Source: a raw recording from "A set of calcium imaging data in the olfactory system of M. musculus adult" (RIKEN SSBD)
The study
In vivo two-photon GCaMP imaging at several levels of the adult mouse olfactory system, comparing activity during nasal airflow (natural breathing, artificial sniffing or continuous flow) and during odors at several dilutions.

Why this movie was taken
It is one of a series pairing two benzaldehyde/ethyl hexanoate mixtures with periodic or continuous airflow. Here: mixture 'BZehx' 1:10000 (read from the file label; proportions unknown) with periodic airflow, about one artificial sniff per 0.6 s (inferred). Cells are olfactory bulb mitral/tufted cells, probably their dendrites in glomeruli (inferred); GCaMP variant not recorded. Both panels show the same 509 x 24 µm strip, 0.66 µm per pixel, enlarged 3x. Top: gray fluorescence, lightly smoothed. Bottom: dF/F against the 41-46 s mean, 4 µm blur: black no change, red +30%, yellow +80%, white +150% or more, blue -25%, cyan -50%. 188 frames, 0.106 s apart, each averaging 3 scans, cover 41.0-60.8 s of a 315 s recording. Odor onset, first of six presentations, is put at about 48 s, inferred and not recorded; offset unknown. No sniff trace, motion or bleaching correction; detector offset not subtracted.

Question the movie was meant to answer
Does fluorescence along the strip change with the sniff cycle or around the inferred odor onset, and if so where, when and in which direction?

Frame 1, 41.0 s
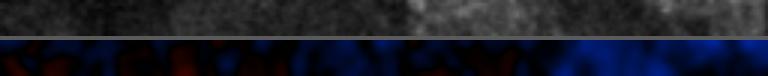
Mitral and tufted cells are the olfactory bulb's output neurons. Each normally sends an apical dendrite into one glomerulus, where axons of sensory neurons sharing one odorant receptor release glutamate onto it. Depolarization and spikes let calcium in, and GCaMP reports it with a lag, while periglomerular and granule cell inhibition can push activity below rest. Sensory neurons also respond to airflow itself, by mechanosensation in other work (PMC8007577), so each sniff can drive a glomerulus without odor. This experiment asks how a dilute benzaldehyde/ethyl hexanoate mixture adds to, or suppresses, that airflow rhythm.

Odor is probably still about 7 s away, so the cells should be receiving only artificial sniffs. Two stretches of tissue have higher resting GCaMP fluorescence, probably dendritic tufts of separate glomeruli with dimmer neuropil or dimmer glomeruli between and beside them, since brightness alone cannot define their borders. The terminal bright stretch and the dim tissue beside it sit together roughly 5–10% below their own pre-odor mean, while the other bright stretch and the long dim part stay within a few percent of theirs. That small coherent dip probably catches a trough between sniff-driven calcium rises, but one frame cannot separate this from slow drift or brain movement.

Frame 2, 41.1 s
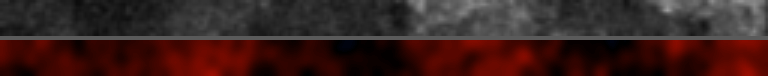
The mitral/tufted dendrites probably begin a sniff-driven calcium rise here, before the inferred odor onset. Within one 0.106 s step, the terminal bright stretch goes from about 6% below its pre-odor mean to about 13% above it. The other bright stretch and a patch of the long dim tissue rise from near baseline to a similar level, about 11–13%. The dim tissue between the two bright stretches gets only slightly above its mean, and the dim part just before the first bright stretch also rises by only a few percent.

If this is neural, one inhalation is probably exciting sensory axons in several glomeruli together, and their glutamate is depolarizing the output cells' tufts. A fast GCaMP could report that within about 100 ms. So rapid a reversal makes slow drift an unlikely cause of the earlier dip. Brain movement remains possible, because dim and bright tissue rise together; repetition about every 0.6 s would support airflow-linked activity but would not exclude movement locked to the sniff.

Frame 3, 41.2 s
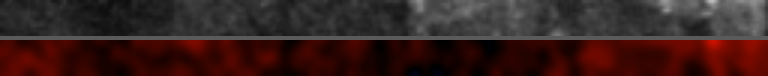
The output cells at the terminal bright stretch keep their calcium raised, and the dim tissue beside them now joins in. The terminal stretch stays about 14% above its pre-odor mean, with a small focus somewhat higher, while the dim tissue between the bright stretches climbs from about 4% to 9%. These neighbors also dipped together at 41.0 s, so they probably share a sniff-driven input, with the dim dendrites or out-of-focus neuropil following about a frame later.

The first bright stretch is already falling, from about 11% to 3%, and the responsive patch of the long dim part slips from about 13% to 8%. These tissues may simply lead in the sniff, peaking a fraction of a frame earlier. Crossing the mean is not a return to rest, because that mean already includes sniff responses. A fast GCaMP halves its signal in roughly 140–280 ms in fly neurons (PMC10060165), so a partial fall in 0.1 s does not by itself require tissue displacement. Odor is still absent by the inferred timing, and only recurrence with later sniffs can establish the rhythm.

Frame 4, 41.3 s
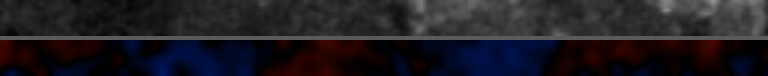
The calcium rise in the output-cell dendrites at the terminal bright stretch is waning. That stretch falls from about 14% above its pre-odor mean to near zero within 0.106 s, and the dim tissue beside it keeps only a faint, patchy excess of about 2%. The first bright stretch sinks further, to roughly 5% below its mean, as does the patch of long dim tissue that rose with it, while the dim segment adjoining the first bright stretch stays slightly positive.

If this is neural, a brief sniff-driven excitation is ending, earlier in some dendrites than in others, and periglomerular inhibition could be helping to shut it off. Since the mean sits inside the sniff swing, the cells need not yet be at rest, and a fast GCaMP could plausibly fall this quickly. A small bright feature in the terminal stretch stays in place, arguing against sideways movement there but not a focus shift. The terminal rise spent about 0.2 s above its mean; the next, if sniff-locked, should begin near 41.7 s.

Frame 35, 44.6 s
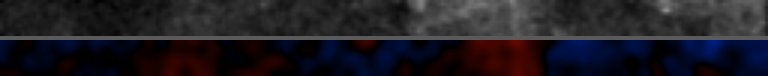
The output cells' dendrites keep a regular rhythm while odor is still about 3 s away: five more calcium rises have followed since 41.3 s, about 0.60 s apart, across the bright stretches and the dim tissue. That is the inferred artificial sniff rate, so airflow alone is probably driving them, and the resting level between rises is not drifting. In the latest cycle the first bright stretch, near its mean at 44.3 s, sinks to about 18% below it by 44.5 s, then recovers to about 5% above within one frame, highest toward the side facing the terminal stretch. The terminal stretch and a patch of the long dim tissue dip with it, but the dim segment just before the first bright stretch falls only about 4%.

The first bright stretch swings as one block with consistent edges, perhaps a glomerular territory. Its rebound fits sniff-driven excitation after a trough, and the fall before it is within reach of a fast GCaMP. Bright features stay in place sideways, to within about 0.1 µm, but sniff-linked focus shift remains an alternative for part of the swing.

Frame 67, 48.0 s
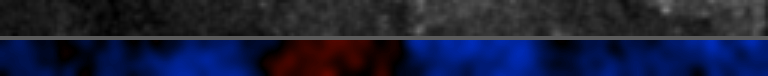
The output cells' dendrites are still following the 0.6 s sniff rhythm as the inferred odor onset arrives, with no sustained odor response yet. The first bright stretch made two larger rises, to about 25%, near 44.7 and 45.3 s, then returned to smaller ones. In the latest cycle it falls from about 6% above its pre-odor mean at 47.7–47.8 s to about 13% below at 48.0 s, much like its dip before 44.6 s. A patch of the long dim part, about 60 µm across, goes from about 16% above to 11% below as a block, so it may be a glomerular territory of its own.

The dim segment just before the first bright stretch runs late and swings little: it peaks near 9% at 47.9 s, as its neighbors fall, and is still about 6% positive now. It also stayed slightly positive at 41.3 s. Glomeruli and output cell types can differ in sniff phase in other work (PMC7378796), so this segment may belong to a different glomerulus with later input or slower inhibition. Such a lag argues against one uniform brightness change, but uneven focus shift across the tissue could still mimic it. Odor effects would need to outlast several sniffs or far exceed them.

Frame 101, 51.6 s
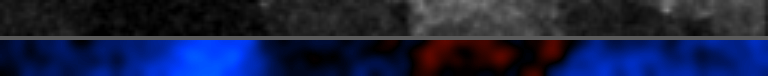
Odor drive reaches the output cells near 48.7 s, several times larger than any sniff response before it. Within one frame the first bright stretch jumps to about 85% above its pre-odor mean, then to at least 135%, where the display partly saturates. The dim patch of the long part reaches about 75% and the dim tissue between the bright stretches about 105%, so that tissue probably contains a responding glomerulus. The terminal stretch follows 0.2–0.3 s later and peaks near 57% on the second burst, while the dim segment before the first bright stretch barely changes. The mixture has probably activated several receptors, with sensory glutamate arriving in two bursts, near 48.9 and 49.5 s. The patch's second peak is only about 40%.

The territories then diverge. The first bright stretch, about 100 µm wide, still bursts with each sniff, though less each time: about 80% at 50.0 s, 53% at 50.6 s and 47% at 51.3 s. The patch has fallen below its mean by 49.8 s, reaches about 25% below, and almost loses its sniff rhythm; the tissue between the bright stretches drops more mildly. In other work, early-activated glomeruli recruit prolonged inhibition of output cells in later ones (PMC12236928); such inhibition, or adapted sensory neurons, could lower calcium here.

The terminal stretch keeps a full sniff swing while the patch loses its own. A shared focus shift cannot easily do that, so the patch's rhythm is probably largely neural.

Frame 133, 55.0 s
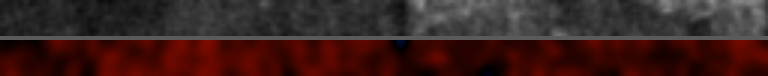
The output cells drift back toward a sniff-dominated state. The dim patch, still about 25% below its pre-odor mean at 51.7 s, begins to respond to sniffs again from about 52.4 s, crosses its mean at 53.1 s, and now swings from about −18% at 54.6 s to +18% at 54.9 s, so its suppression was temporary and sniff-timed excitation reaches it again. Over the same sniffs the first bright stretch's peaks shrink steadily, from about 39% at 51.9 s to 25% at 53.7 s and 11% at 54.9 s. Residual odor may be clearing from the nose, or inhibition and sensory adaptation may be wearing off; with offset unknown, the movie cannot say which.

Within this sniff, the first bright stretch rises above its mean first, the dim patch and it peak together at 54.9 s, and the terminal stretch and the late dim segment peak a frame later, at 55.0 s. Different sensory latencies or local inhibition could stagger glomeruli this way, although uneven sniff-locked focus shift could contribute.

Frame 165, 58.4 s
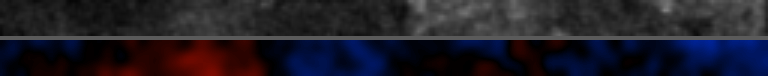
The output cells remain in the sniff-dominated state, with neither the sustained dip of the dim patch nor the odor-sized bursts of the first bright stretch. The patch has not simply recovered: its sniff peaks have grown from about 20% above its mean near 55.5 s to 25% by 57.9 s, against 13–18% before odor, perhaps through rebound excitability or stronger sensory drive. In the latest cycle the tissue goes from above its pre-odor mean at 58.0 s to below it everywhere by 58.2 s, deepest in the two bright stretches (about 17–19%) and shallowest in the late dim segment (about 6%).

Recovery is staggered. By 58.4 s the dim patch has jumped to about 9% above its mean and the first bright stretch is back near its own, while the late dim segment and terminal stretch stay 6–8% below. This repeats the early and late groups seen near 55 s, as expected if sensory input reaches glomeruli at different sniff phases. Here the patch leads the first bright stretch.

Bright features hold their place sideways through the dip, so any movement contribution would have to be a sniff-locked focus shift added to real calcium changes.

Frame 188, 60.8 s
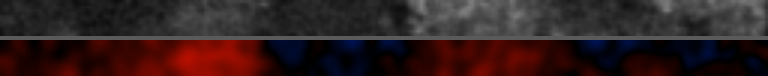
The output cells end the clip still following the sniff cycle, with no odor-sized bursts or sustained suppression visible. The dim patch keeps its enlarged sniff response, peaking about 24–29% above its mean in most of these cycles. At 60.5 s the dim tissue between the bright stretches is still about 6% above its pre-odor mean while the first bright stretch is already slightly below its own. By 60.7 s everything is below, with both bright stretches down about 12–17%. Within one frame the dim patch then jumps to about 18% above and the first bright stretch to about 9%, while the terminal stretch only regains its mean and the late dim segment stays slightly under.

The same early and late groups thus recur near 55, 58 and 61 s, which favors glomerulus-specific timing of sensory drive and inhibition over random noise. The late segment's shallow dips may partly reflect the unsubtracted detector offset, which shrinks dF/F in dim tissue, but the dim patch swings strongly despite being dim too.

Overall, airflow-linked swings span the strip throughout. Odor added a large excitation of several territories from 48.7 s, followed by local changes of opposite sign, clear from about 50 to 53 s, that then faded.

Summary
Mitral/tufted dendrites receive glutamate from receptor-specific sensory axons, while local interneurons can hold their calcium down. Before odor, every stretch of the strip rose and fell about every 0.60 s, by about ±14–16% in the bright stretches and the dim patch and ±5% in the late dim segment, as expected for excitation by each artificial sniff.

Near 48.7 s odor drive arrived. The first bright stretch reached at least 135% above its mean, the dim tissue beside it about 105%, the dim patch about 75%, and the terminal stretch 57% on a second burst near 49.6 s; the late dim segment hardly responded. The patch then fell below its mean at 49.8 s and stayed about 20–25% below until about 52.3 s. The first bright stretch instead kept bursting with each sniff, from about 80% at 50.0 s down to pre-odor size by about 54.5 s. The patch's rhythm returned from about 52.4 s and later exceeded its pre-odor size.

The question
Largely answered. Fluorescence follows the sniff cycle along the whole strip. In the two continuous-flow trials of the same strip the 0.6 s rhythm before odor is nearly absent, so it depends on pulsed airflow. That alone does not exclude movement locked to the pulses, but sideways shifts are only about 0.1 µm.

Around inferred onset, four territories rise from 48.7 s: the patch, the first bright stretch and the tissue beside it first, the terminal stretch 0.2–0.3 s later. Afterwards the patch, and more weakly the tissue between the bright stretches, go negative while the first bright stretch stays positive. Odor still excites the same territories in continuous flow, so odor excitation does not need sniff pulses. Odor and sniff timing were not recorded, this is one presentation, the largest responses saturate the display, and focus shift may add to the fast swings.

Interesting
1. The patch nearly loses its sniff rhythm while suppressed (about ±16% to ±2%), although the terminal stretch keeps its own and the first bright stretch's roughly doubles. It does so again with the companion EHXbz mixture. Inhibition recruited by the strongly driven glomeruli, or adapted sensory neurons, may block airflow drive there, making its rhythm largely neural rather than motion. In continuous flow the patch dips only about 10%, as if much of the larger dip were lost airflow drive. Fairly sure of the loss, unsure of its cause. Test: record sniff and a calcium-insensitive second fluorophore, and image sensory axons and output dendrites together.

2. After about 56 s the patch's sniff peaks (about 24–29% in most cycles) exceed pre-odor ones (13–18%). This could be rebound excitability, recovery of sensory drive, or lingering odor. Fairly sure of the increase here, but it is smaller with the companion mixture. Test: average all six presentations against clean-air trials, with odor concentration measured at the nose.

3. The terminal stretch responds to this mixture in both airflow modes but hardly to EHXbz, although neighboring territories respond to both. It may house a receptor favoring one component. Moderately sure, with one presentation per trial. Test: present each odorant alone at matched dilutions.

4. Sniff timing differs locally: the patch and first bright stretch lead the terminal stretch by roughly 25–35 ms and the late segment by 55–80 ms, before and after odor. Glomeruli may differ in sensory latency or inhibition, or in mitral/tufted mix, since those cells differ in sniff phase in other work (PMC7378796). Modestly sure, because uneven focus shift could contribute and the lags are shorter than a frame. Test: average by recorded sniff phase, change sniff rate, and label mitral and tufted cells separately.

